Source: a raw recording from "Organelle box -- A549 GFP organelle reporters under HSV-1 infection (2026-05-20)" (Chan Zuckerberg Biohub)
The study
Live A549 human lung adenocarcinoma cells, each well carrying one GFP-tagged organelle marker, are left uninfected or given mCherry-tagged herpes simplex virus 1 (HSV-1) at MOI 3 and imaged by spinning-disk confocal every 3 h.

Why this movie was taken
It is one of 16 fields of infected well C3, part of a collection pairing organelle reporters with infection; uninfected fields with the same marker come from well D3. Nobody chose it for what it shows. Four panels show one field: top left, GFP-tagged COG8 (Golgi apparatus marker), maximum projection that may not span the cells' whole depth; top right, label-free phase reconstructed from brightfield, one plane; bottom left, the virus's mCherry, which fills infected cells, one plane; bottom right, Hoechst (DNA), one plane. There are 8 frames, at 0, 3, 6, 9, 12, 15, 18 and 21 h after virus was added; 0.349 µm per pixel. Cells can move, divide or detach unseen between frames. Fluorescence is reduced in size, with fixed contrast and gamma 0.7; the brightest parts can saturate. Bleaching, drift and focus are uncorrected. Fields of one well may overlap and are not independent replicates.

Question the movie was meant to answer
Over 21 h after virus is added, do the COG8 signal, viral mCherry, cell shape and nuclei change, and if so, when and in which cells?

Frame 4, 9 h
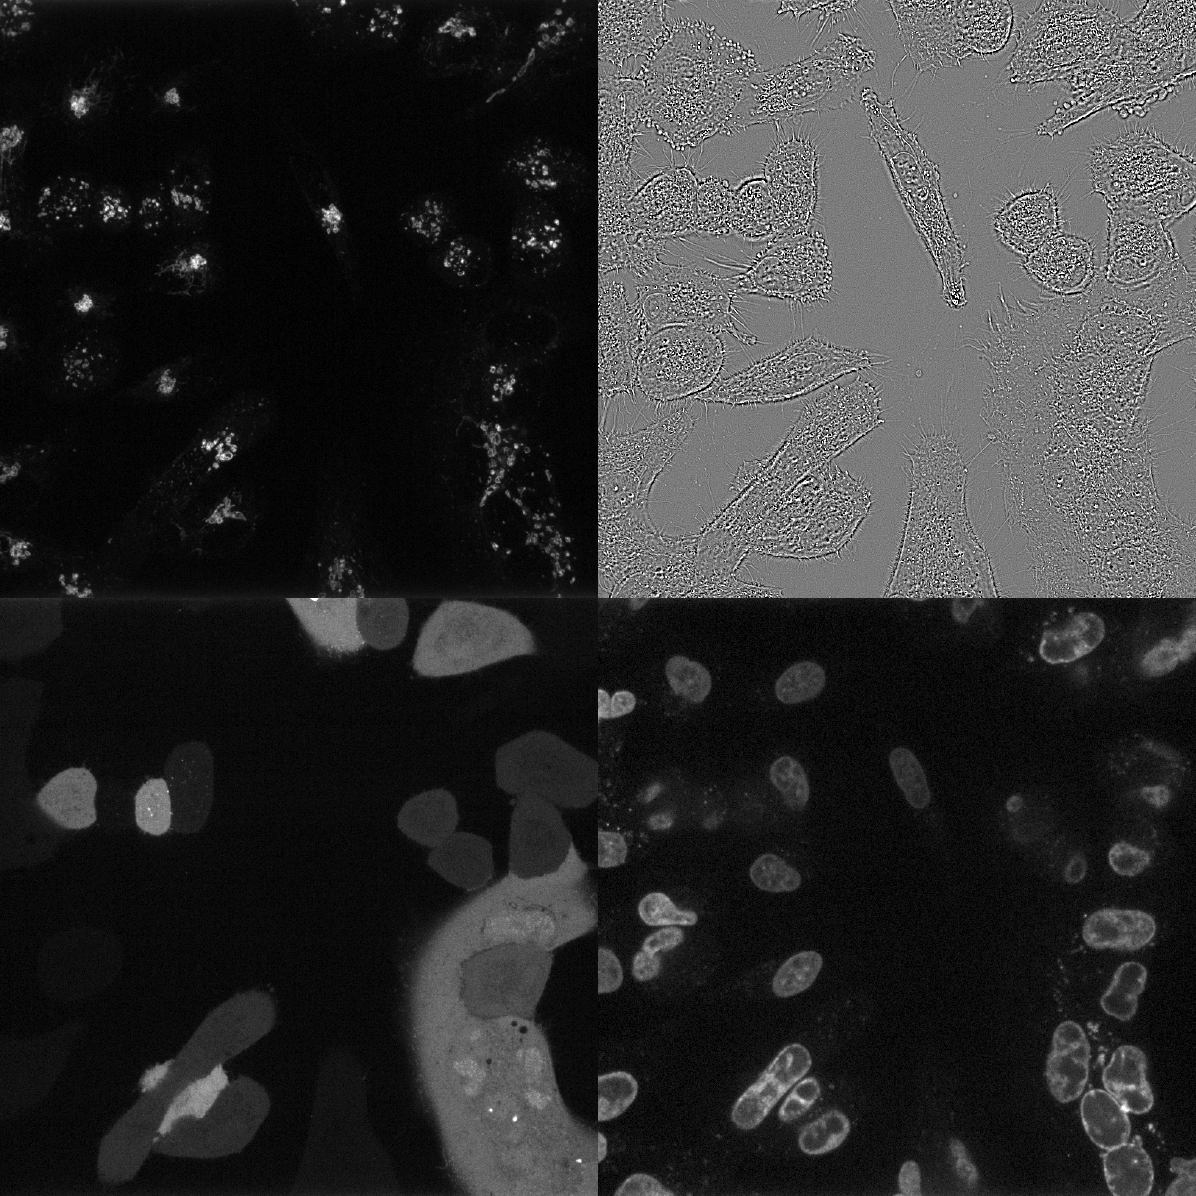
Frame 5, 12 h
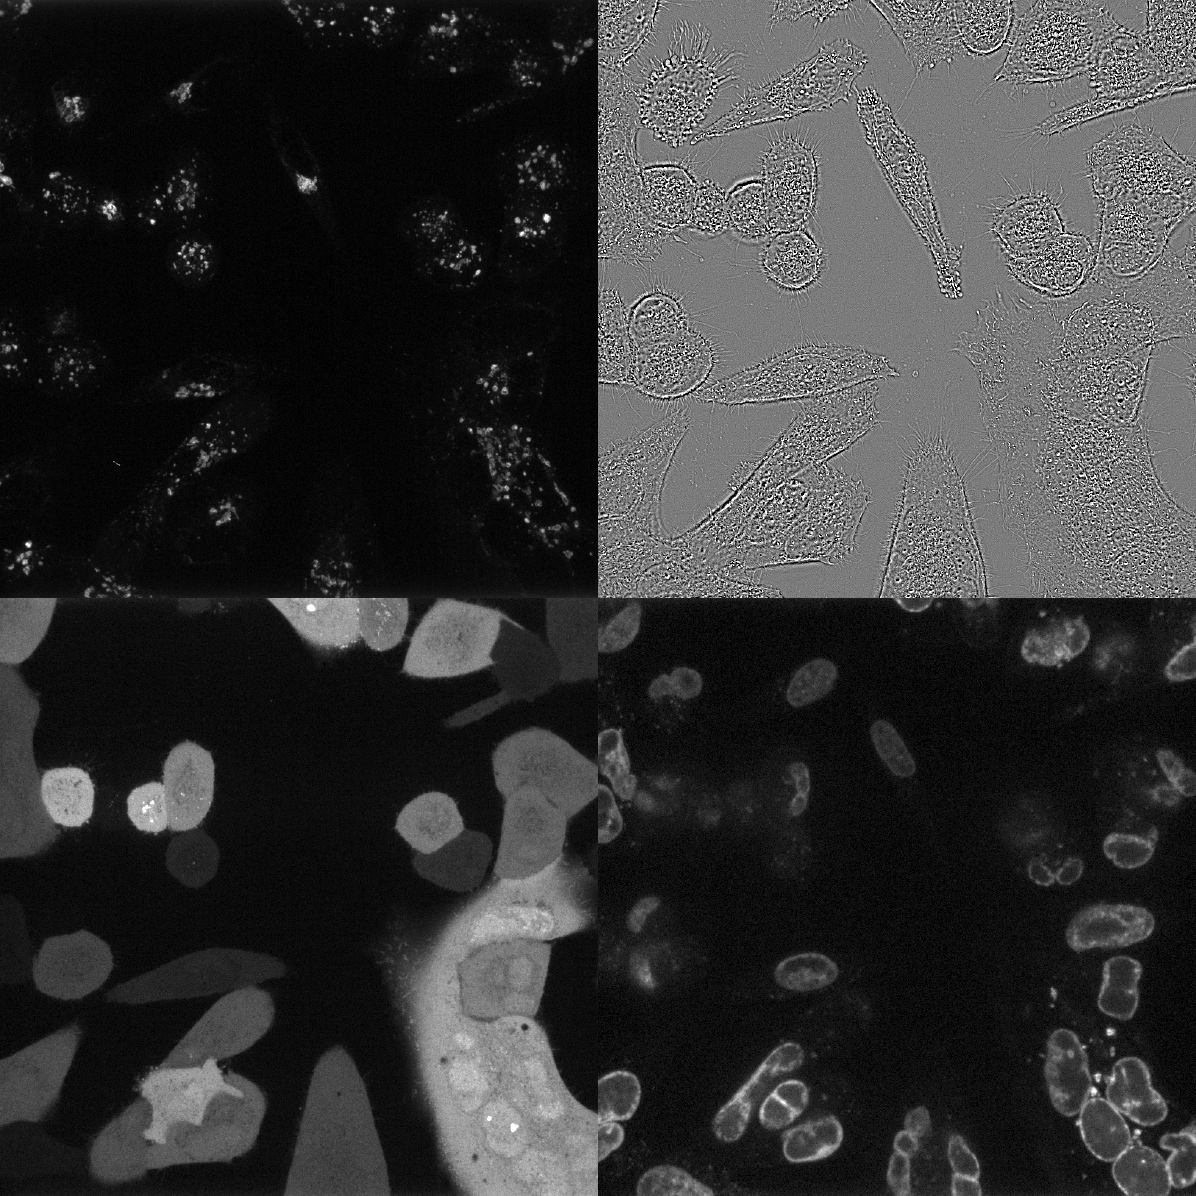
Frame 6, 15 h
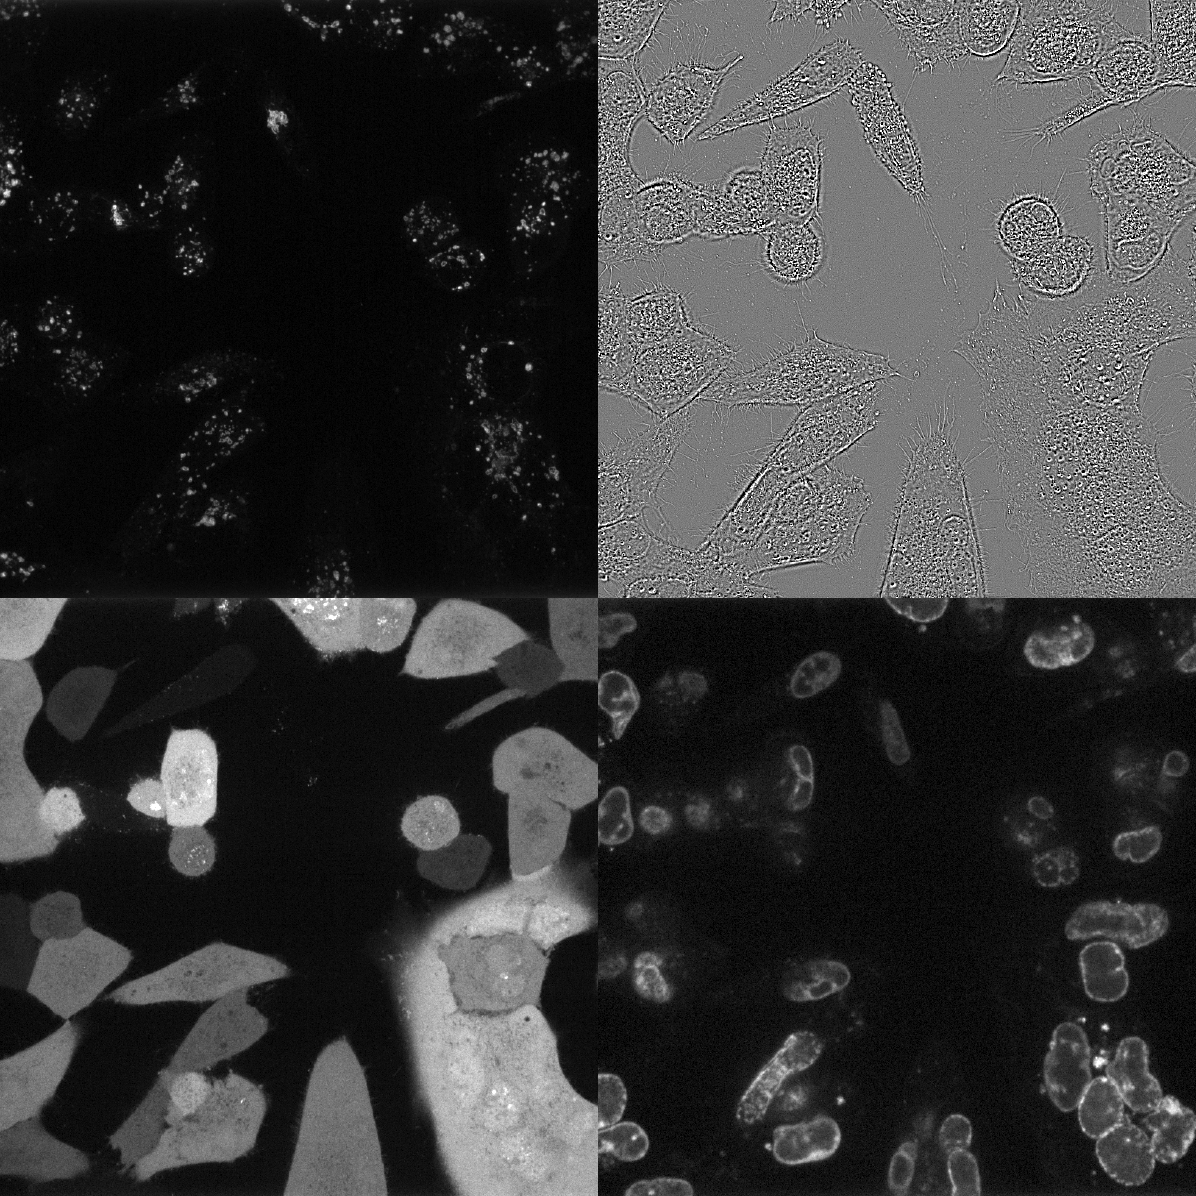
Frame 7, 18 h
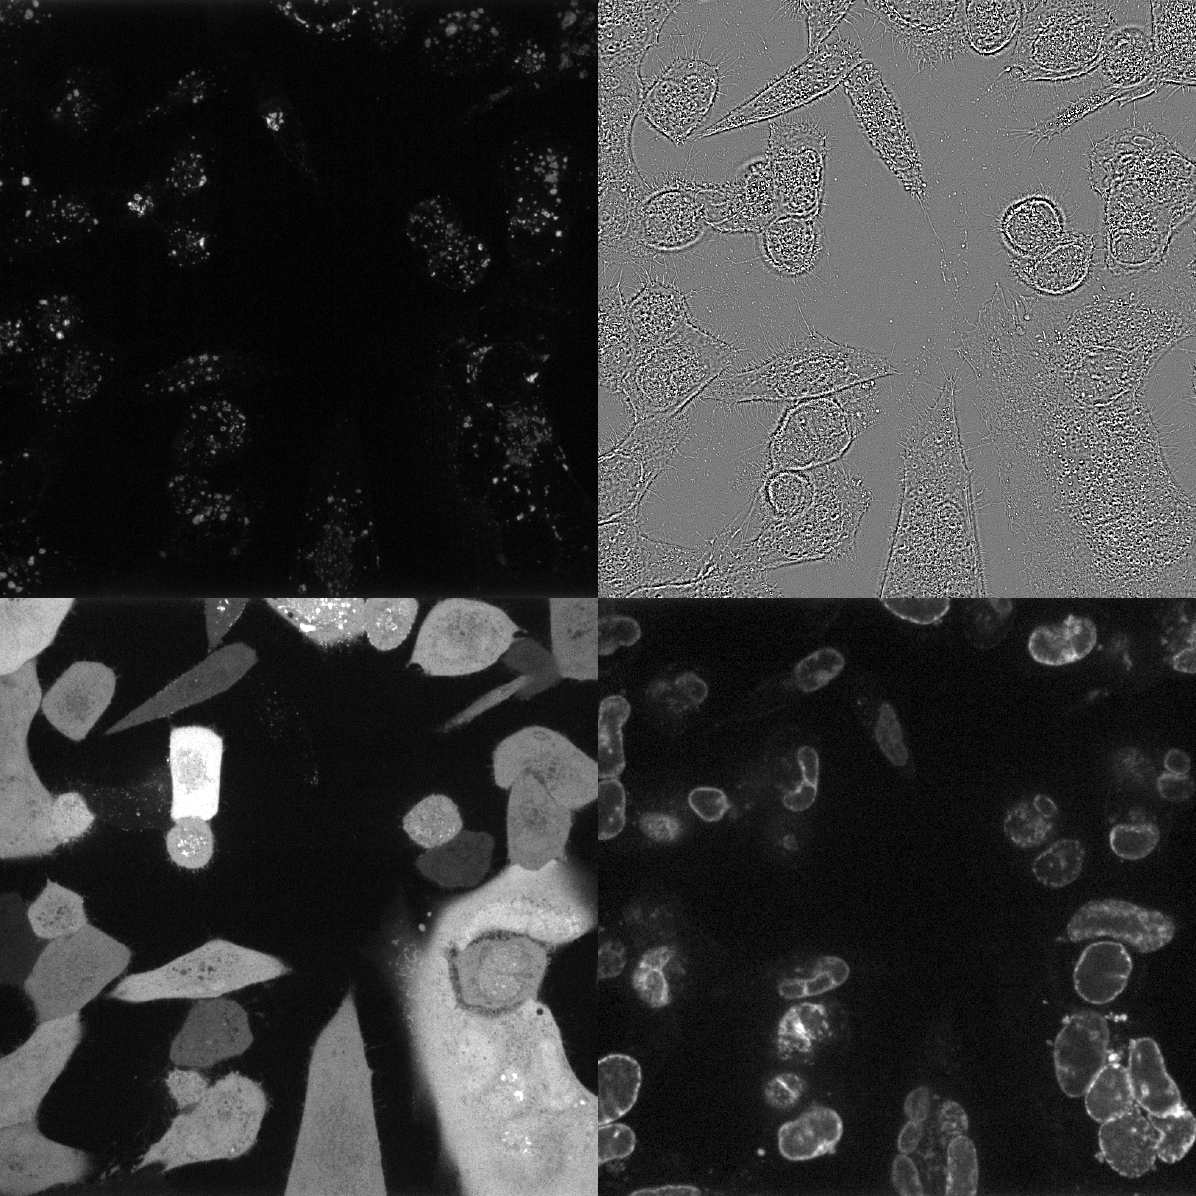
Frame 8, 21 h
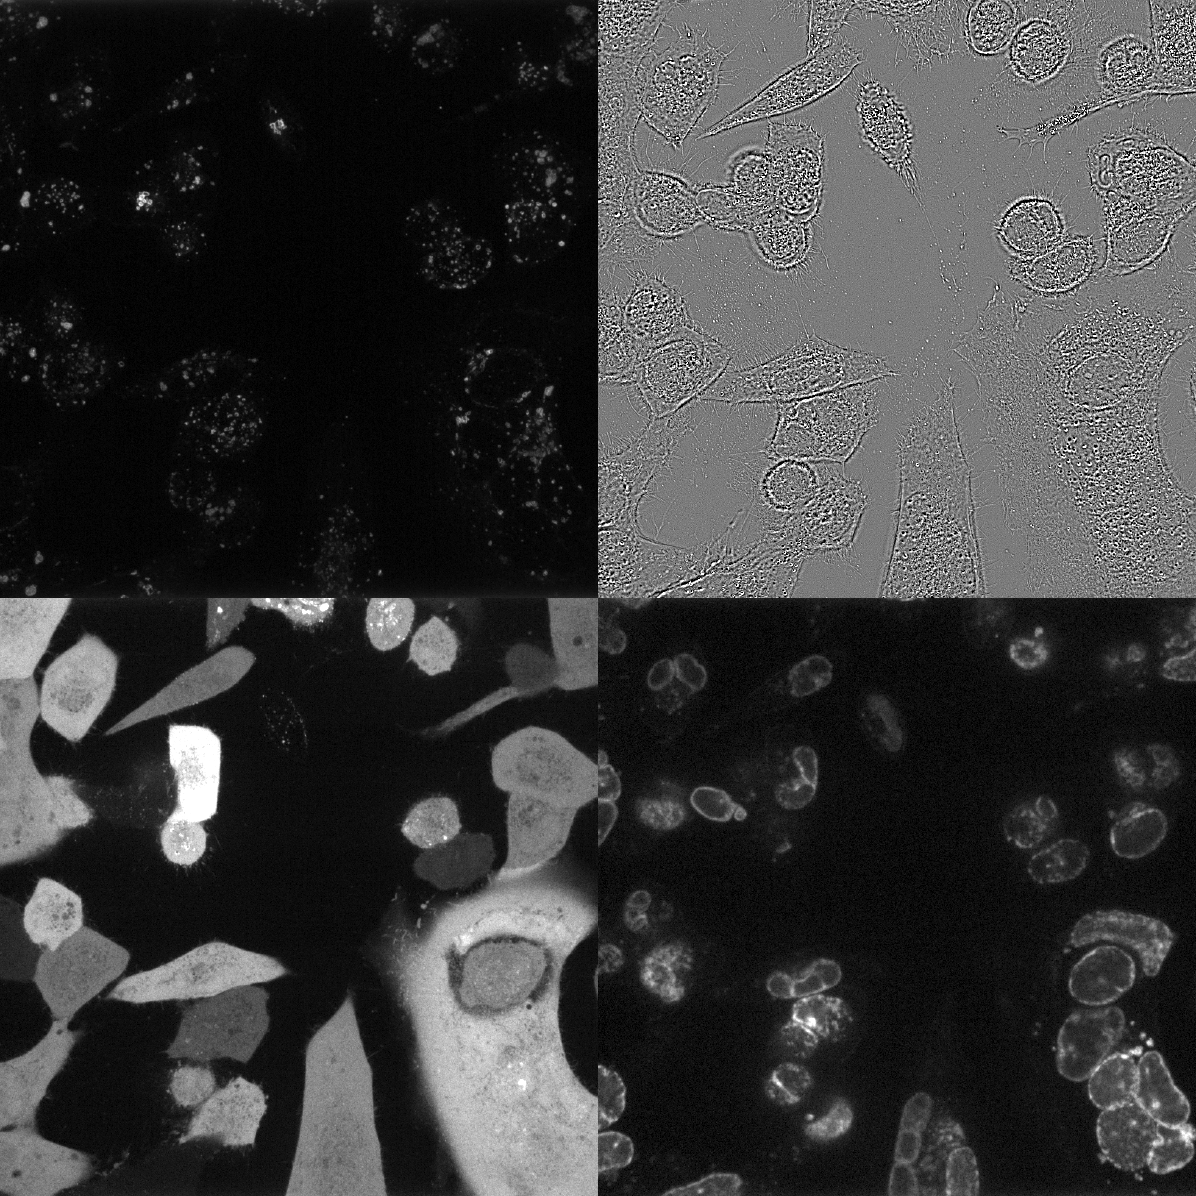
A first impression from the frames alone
The last cell without diffuse mCherry gathers mCherry puncta while keeping a compact Golgi. Seen: puncta appear on this cell at 15 h and become more numerous by 18-21 h, when they seem partly to follow its outline. COG8 stays in one compact cluster and no clear diffuse mCherry develops. Inference: puncta may be bound or engulfed debris or vesicles from infected cells, seen while productive infection fails or has not begun. The cell is also among the most isolated, which fits a contribution of contact spread. However, if MOI 3 describes effective Poisson delivery, about 5% of cells would get no infectious particle, so one holdout can be chance; its puncta are the more unusual part.

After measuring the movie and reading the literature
Late mCherry-negative cell gains red specks
One cell that had not filled with the virus's red protein 21 hours after herpes virus was added gained dozens of red specks while its Golgi stayed in one or two pieces but faded; whether the specks came from infected neighbours or from the cell itself cannot be told.

The source of the puncta is not resolved. The tests needed, depth imaging with membrane and lysosome markers and a stain for viral genome or ICP4, cannot be run on this record, and one test I could run counted against a simple uptake-first account.

The observation itself holds, in one cell. By 21 h almost every nucleus in the field is filled with viral mCherry. A spindle-shaped cell is not, yet it gains 9, 25 and 36 red spots at 15, 18 and 21 h, against 0 and 1 at 9 and 12 h; shifted outlines average below 0.25. Its nuclear excess, at most 1.05, lies within the range of 88 low-signal nuclei, while the same measure sees its neighbour convert. COG8 stays in one or two pieces, though it fades 66% against 57% for the frame; the neighbour's Golgi breaks into five to eight. mCherry is one plane, so projection did not make the spots, but rounding or focus may inflate their rise.

Two details fail: the cell touches an mCherry-positive cell at 15-18 h, and spots do not favour its rim. A second cell at left may be another holdout, but haze prevents a call.

Capture of material shed by infected neighbours is my leading inference, at about even odds. Specks reach bare substrate in all four infected fields from 12-18 h, comparable clusters are absent from two uninfected fields, and this cell holds spots for 6 h without detectable diffuse signal. Against it, 0 of 93 negative nucleus observations at 6-12 h had four or more spots, while 26 of 111 weakly positive ones did. In 5 of 5 traced converters spots were not seen before diffuse signal rose, and dim cells had spots at 6-9 h when substrate specks were still absent. So the cell's own weak or starting reporter, packed into vesicles, is a serious rival. Autofluorescence under stress is less likely; small clusters did occur at 0-3 h. Spot density exceeds substrate over 200-fold, so settling alone is inadequate.

Resistance or abortive infection is not shown: one clear holdout among about 123 nuclei in four possibly overlapping fields can be chance.

No paper accompanies the record. The nearest opened paper, PMC5923088, shows dyed microvesicles from HSV-1-infected cells on and inside naive cells; late or non-expressing cells (PMC6570482) and Golgi fragmentation (PMC7948757) are known. What remains is a single live sequence whose cause is untested.

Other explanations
1. The cell's own weak or starting reporter, concentrated in vesicles or lysosomes (about 40%). For: 26 of 111 weakly positive observations (nuclear excess 2-40, 6-21 h) carry >=4 spots, versus 0 of 93 negatives at 6-12 h; 5 of 5 traced converters gain spots together with diffuse signal. Against: this cell has spots for at least 6 h with no detectable nuclear excess. Movie ends too early to refute it.
2. Autofluorescent lysosomes or stress granules (about 8%). For: small red clusters of 4-5 spots occur in infected-well fields at 0-3 h before reporter is expected; cell shrinks; faint Hoechst-channel specks at 18-21 h. Against: no GFP enrichment at spots (median 9.5-10.5 grey), 35 or more spots, and controls reach only 6; but controls are confluent, not stressed.
3. Noise, drift, display scaling (<2%): spots follow the cell and shifted outlines are almost empty.
4. Isolation from contact spread explains escape: contradicted at 15-18 h by contact with a positive cell; contact earlier is not excluded or quantified.
5. Chance non-delivery at MOI 3: one clear holdout of about 123 nuclei in four possibly overlapping fields at 21 h needs no special resistance, but effective MOI is unknown.

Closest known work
Nearest, PMC5923088 (opened in passages): red-dyed microvesicles from HSV-1-infected HOG cells were seen attached to and inside naive cells. Same: possible transfer as puncta. Differs: purified vesicles, dye, fixed cells. Left as new: only a live one-cell sequence of puncta with undetected diffuse reporter and a compact Golgi, source unproved.
PMC5742154 (opened in passages): review, HSV-1 L-particles deliver viral proteins to uninfected bystanders; no such imaging in passages read.
PMC6570482 (opened in passages): live single-cell HSV-1 imaging; about half of fibroblasts ICP4-positive in primary infection at MOI 2, later peaks attributed to secondary infection, abortive cells. Same: late or non-expressing cells. Differs: no such puncta in passages read.
PMC7948757 (opened in passages): Golgi fragmentation late in HSV-1 infection in fibroblasts; the change this cell lacks.
PMC11261144 (not opened, abstract): mCherry released by tumour cells taken up by neighbours; cell-penetrating tag, no virus.

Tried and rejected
Automatic holdout outlines at 6-15 h merged with neighbours; replaced by hand outlines. Nuclear census in a check mixes haze and puncta; repeated with spot-masked local background, which drops nuclei lacking nearby bare substrate. Nuclear segmentation failed for C_3_14 cell B at 6 and 18 h; hand discs used instead. Spot counts in bright cells are masked and mean nothing there. Rim enrichment not supported; Golgi overlap low: 3/12, 3/26, 4/37 spots. My earlier claim that puncta often mark cells before they convert was tested and withdrawn. The blebbing C_3_6 edge cell has puncta and a fragmenting Golgi, so is not a second holdout.

